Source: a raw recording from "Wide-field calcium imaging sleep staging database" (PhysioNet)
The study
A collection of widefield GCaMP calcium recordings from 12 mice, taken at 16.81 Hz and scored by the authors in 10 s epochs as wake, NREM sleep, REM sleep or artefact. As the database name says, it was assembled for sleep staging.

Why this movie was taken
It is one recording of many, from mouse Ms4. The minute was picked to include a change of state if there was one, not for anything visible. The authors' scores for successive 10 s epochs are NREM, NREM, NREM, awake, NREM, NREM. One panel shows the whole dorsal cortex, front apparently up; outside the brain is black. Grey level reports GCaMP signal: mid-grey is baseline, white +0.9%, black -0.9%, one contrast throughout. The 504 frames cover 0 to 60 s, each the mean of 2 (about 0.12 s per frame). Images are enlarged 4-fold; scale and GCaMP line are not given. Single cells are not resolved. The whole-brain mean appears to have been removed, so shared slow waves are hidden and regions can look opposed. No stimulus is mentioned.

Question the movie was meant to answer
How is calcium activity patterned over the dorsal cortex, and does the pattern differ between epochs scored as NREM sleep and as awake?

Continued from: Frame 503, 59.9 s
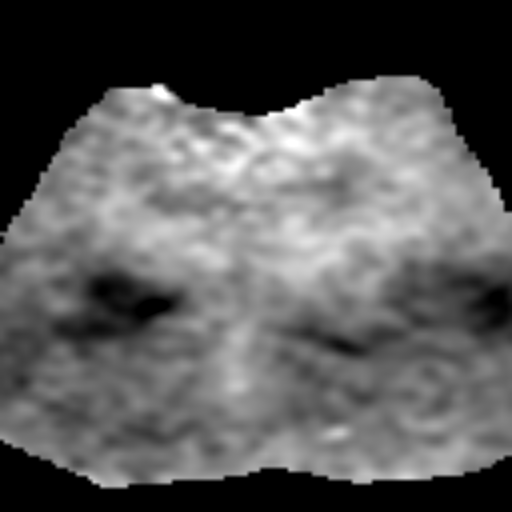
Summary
The dorsal cortex works as coupled areas whose neurons fire together through callosal, corticocortical and thalamic links, and GCaMP reports their pooled calcium. During scored NREM (0-30 s), activity moved irregularly among regional patterns lasting from about 0.2 s to a few seconds. Parietal-somatosensory cortex burst in both hemispheres at 1.5-3 s, frontal episodes followed at 4.5-8.5 s, and posterior active periods came at 10, 15, 17.6, 20.2-21.3 and 23-24.5 s, with another paired parietal burst at 28.4 s. The midline then brightened, and from 29.4 s, just before the scored awakening, parietal-somatosensory cortex fell for several seconds (29.8-31.8 and 33.8-37 s) while sensorimotor and anterolateral cortex rose. Contrast then flattened. After NREM scoring resumed, frontal cortex was strongly active at 41.3-42.1 s, visual cortex swung mainly in one hemisphere at 46-52 s, posterior activity shifted forward at 57.0-57.6 s, and a bright midline again led into parietal lows by 59.9 s. Spontaneous NREM active and silent periods and arousal could explain much of this, but blood volume, movement and mean removal probably shaped some of it.

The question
The movie answers partly. Activity is regional and often mirror-image, with one-sided exceptions (6.5, 46.3 s). A clear change surrounds the one awakening: strong bursts shared by both parietal areas occur in all three NREM epochs before it and none in the awake epoch, where paired lows fill about half the time. But that pattern persists into the next NREM epoch, whose average map is nearly the same as the awake one (correlation 0.87), and contrast is similar in all epochs. Other recordings of this mouse disagree: in one, three of four awake epochs resemble the awake map more than either NREM epoch does; in another the same pattern fills 30 s of scored NREM. The map alone therefore does not identify the state. There is only one awake epoch here, and removal of the whole-brain mean hides the shared slow waves most likely to distinguish NREM.

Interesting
1. The same order occurs at 28.4-30.5 s and 57-60 s: paired parietal burst, bright midline, then parietal and lateral lows about a second later. The end maps are almost identical (correlation 0.96), though only the first is scored awake afterwards. The second could be a brief arousal inside a NREM epoch. I am confident of the match, not of its cause. EEG, muscle activity and video at finer time steps would test it.

2. Parietal-somatosensory cortex both bursts (28.4 s) and dips (34, 53.3, 55.0, 59.9 s). Fine vessel-like streaks are bright in the bursts at 10, 21 and 24 s and dark in the awake lows, but the burst at 1.5-3 s largely lacks them. It may be a hub that switches readily, with vessels imprinting on its signal. I am confident that it recurs but not that every dip is neural. Haemoglobin-corrected fluorescence and local field potentials, with the mean restored, would decide.

3. Visual cortex in one hemisphere swings about twice as far as its partner (15.2, 46.3, 51.2-51.5 s). The two sides still move together moderately overall (correlation 0.54), so this could be weak callosal coupling of local active periods, or unequal expression or optics. I am sure of the asymmetry, less of its cause. Bilateral electrodes, with callosal silencing, would test it.

